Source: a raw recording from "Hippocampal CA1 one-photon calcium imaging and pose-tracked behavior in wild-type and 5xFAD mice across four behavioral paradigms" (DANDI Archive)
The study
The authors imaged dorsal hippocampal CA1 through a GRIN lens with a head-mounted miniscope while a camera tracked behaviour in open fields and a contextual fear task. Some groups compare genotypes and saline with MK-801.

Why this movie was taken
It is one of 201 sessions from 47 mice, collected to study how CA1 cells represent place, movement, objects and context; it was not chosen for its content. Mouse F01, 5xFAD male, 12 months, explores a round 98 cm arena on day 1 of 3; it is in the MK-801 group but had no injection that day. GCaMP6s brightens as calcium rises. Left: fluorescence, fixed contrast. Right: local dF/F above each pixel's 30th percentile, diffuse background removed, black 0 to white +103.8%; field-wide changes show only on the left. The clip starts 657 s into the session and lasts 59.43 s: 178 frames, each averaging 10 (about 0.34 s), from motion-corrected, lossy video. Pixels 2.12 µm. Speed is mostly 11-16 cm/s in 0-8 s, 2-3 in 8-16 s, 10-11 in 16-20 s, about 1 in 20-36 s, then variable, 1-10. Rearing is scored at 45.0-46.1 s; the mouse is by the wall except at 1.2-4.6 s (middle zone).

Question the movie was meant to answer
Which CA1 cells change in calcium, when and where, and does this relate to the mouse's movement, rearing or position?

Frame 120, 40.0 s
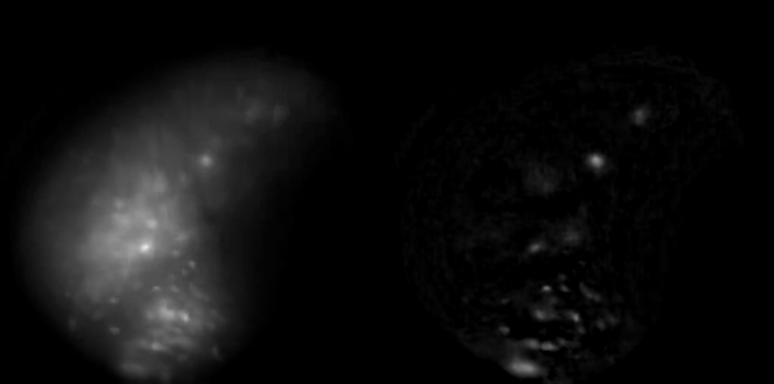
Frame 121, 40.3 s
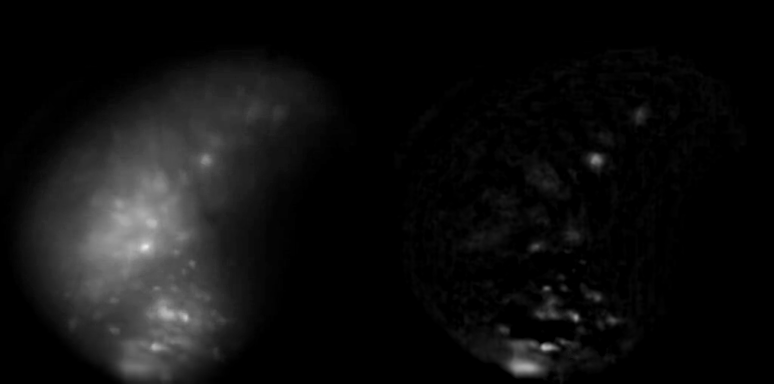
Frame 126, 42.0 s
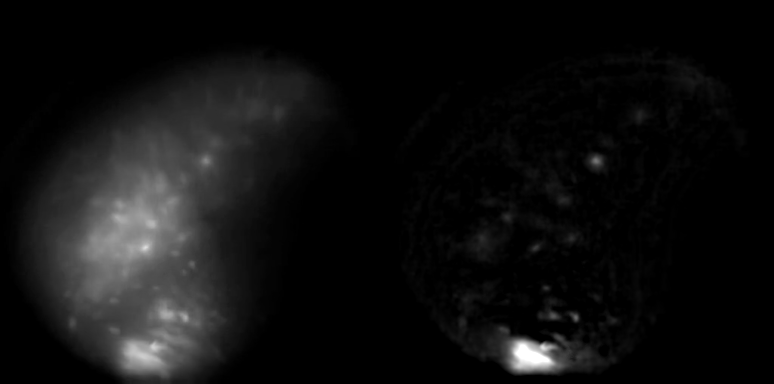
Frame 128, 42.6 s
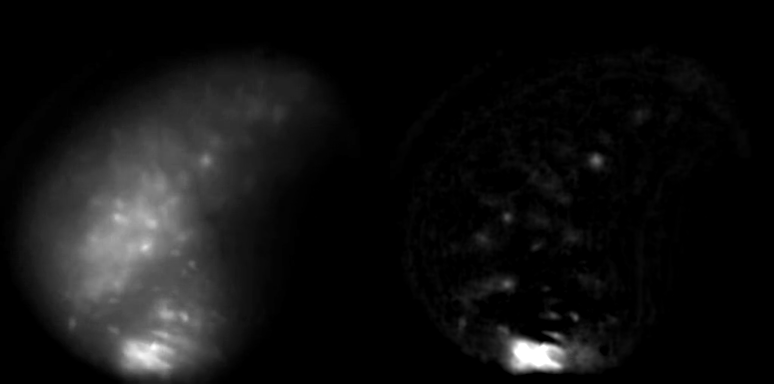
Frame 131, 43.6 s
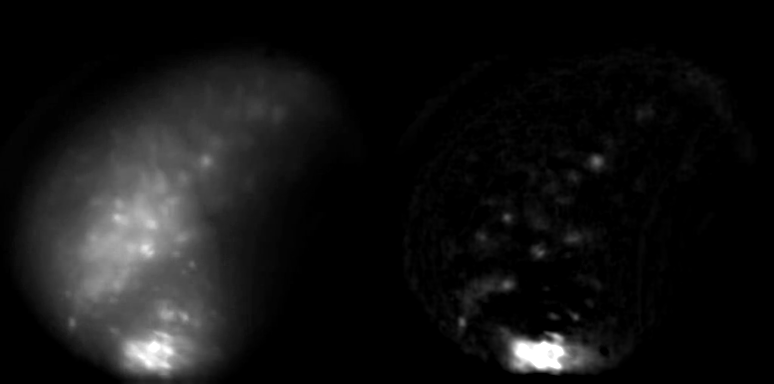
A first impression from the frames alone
A slow, confined, travelling calcium event far larger than one cell. Frames show a broad patch emerging at about 39.6 s in raw fluorescence and dF/F. It saturates the dF/F scale by 42 s, shifts its active zone along the rim over about 4 s while the starting side fades, and is still raised at 59.4 s. Ordinary CA1 firing elsewhere in the clip is in single, scattered cells. Known from other work: indicator-related calcium waves in CA1 (5-25 µm/s, PMC11265795) are slow and confined. The front here, about 35 µm/s in the earlier note, is somewhat faster. Inference: such a wave, local epileptiform recruitment or a glial-like wave are all open. Scored rearing began about 5 s after onset, so it did not start the event.

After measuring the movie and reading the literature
Slow calcium waves in mouse hippocampus, possibly sensor-induced
In one-minute clips from two of five mice, one an Alzheimer's model and one normal, patches of hippocampus up to about a third of a millimetre across lit up and spread over seconds, resembling abnormal waves already linked to heavy viral expression of the calcium sensor, although the cause was not tested here.

What cannot be tested comes first: there is no electrical recording, histology or second channel, so the cause and the cell type remain inference.

What is seen is strong. Near 40 s a patch of CA1 at the lower edge of F01's field brightens in the raw panel, and it fades only partly by the end. Rim tissue that had never exceeded about 40 grey levels reaches 178-255. There is a quick first step over the lower field, then a bright zone crosses the lower cluster over 4-5 s while its starting side dims. Later onset goes with distance from the origin (rho 0.75, shuffled limit 0.23). The patch resolves into many cell-sized and process-like objects, so this is recruitment of tissue, not one cell. Fixed structures barely move, and averaging or display processing could not create it.

The same kind of event appears in 3 of 6 movies: four events in 2 of 5 mice. The same mouse a day later, about 7 min after MK-801, has a larger one starting at the same rim. Wild-type F34 has two. One uniform detector finds 32-39 frames with large patches in these three movies and none in the other three. Amyloid genotype is thus not required, though rates cannot be compared with so few animals. In S1, rearing came about five seconds late and earlier, faster running had no such effect.

The nearest known result is the calcium microwave after AAV indicator expression: 200-300 µm, plateau-like, 5-25 µm/s, favoured by high titre. Size and vector fit, with about 1e13 vg/mL injected. Speed fits less well. Estimates span 21-48 µm/s here, 16-48 in the same mouse next day, and 68-197 and 23-75 in F34, so one event is too fast and three overlap only at the low end. Three mice described with the same indicator and promoter show nothing in their minute. I therefore hold a sensor-related wave at about 60%. Local epileptiform recruitment is the main rival; averaging hides fast rhythm, and the two may overlap. A glial contribution is open. Spreading depolarization seems less likely because patches are small, but the recovery test was informative in only one event and intermittent there.

Little is new biology. What is left as new is the setting: freely moving, one-photon, CAG-driven expression. The practical point is narrow but useful: in 2 of 5 mice sampled, cells inside such patches would yield long, synchronous transients, and the record does not mention them. Scanning all 201 sessions would show how common this is. Persistence under MK-801 rests on one session.

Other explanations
1. Local epileptiform recruitment independent of the sensor: ~20%. For: abrupt first step, speeds above the microwave range, field-wide rise. Against: no obvious behavioural arrest in the supplied speed for 3 of 4 events (F34 was nearly still in its first, and already still beforehand); also in one wild-type mouse. Rhythm faster than ~1.5 Hz cannot be seen at 0.34 s per frame. Sensor expression may itself cause hyperexcitability, so this overlaps with the best explanation. The kainic-acid wave (PMC4770289) followed field-wide flashing, not seen here.
2. Glial wave (CAG is not neuron-specific): ~8%. For: process-like elements. Against: cell-sized objects at sites of ordinary transients.
3. Spreading depolarization: ~6%. Against: patches of 0.02-0.05 mm2. Its silencing test is weak: in S2 fast rises inside the patch were 0.002 of pixels before, 0 at 42-47 s, 0.0027 at 47-52, 0 at 52-57, then 0.0025; F34's patch had none before, so it is uninformative; S1 ends too soon.
4. Tissue shift, tilt or focus: ~4%. Against: fixed structures move <=0.5-0.7 px while rim points brighten about eight- to ninefold. Axial shift at the lens edge is not fully excluded.
5. Ordinary place, speed or rearing activity: ~2%. Rearing came ~5 s after S1 onset and faster running earlier produced no such event; position tuning itself was not tested.

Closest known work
Nearest: PMC11265795 (opened, passages), hippocampal calcium microwaves after synapsin-AAV indicator expression. Same: CA1, GCaMP6s AAV near 1e13, 200-300 µm patches, plateau-like, wild-type and disease-model mice. Differs: two-photon; synapsin promoter; 5-25 µm/s, slower than most estimates here; no miniscope/GRIN, CAG or MK-801 found in the passages read. Left as new: 4 events resembling these in freely moving one-photon CAG recordings of 2 mice.
PMC4770289 (opened, passages): CA1 waves in freely moving mice after kainic acid. Same: miniature microscope, strong wave without convulsion. Differs: convulsant-driven, after field-wide flashing.
PMC12405281 (opened, passages): 5xFAD CA1 miniscope with LFP, syn-GCaMP6f at 7e12; no spreading wave in the passages returned.
PMC10998915 (not opened, abstract opening only): GCaMP6s, not 6f, in dentate gyrus induces tonic-clonic seizures.

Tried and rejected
- In-plane motion: rejected.
- Right-panel processing or display saturation: rejected, the event is in the raw panel; averaging ten frames cannot create a seconds-long patch but hides fast rhythm and fast travel. Lossy compression and motion correction cannot explain an eight- to ninefold, 0.02 mm2 rise. The excerpt ends before S1 recovers.
- First automatic S1 mask picked the central cluster; that row is not used.
- A single front speed (24 µm/s) in my first draft: withdrawn, as regression direction alone moves it to 36-48.
- 'Cells active again within seconds': narrowed to one intermittent case, S2.
- 5xFAD-only event: rejected, 2 of 4 events are in wild-type F34; a genotype effect on rate is not testable with 5 mice.
- F28 blob at frame 12: ordinary bright cells.
- Last literature search refused, so absence of a miniscope report is not established.

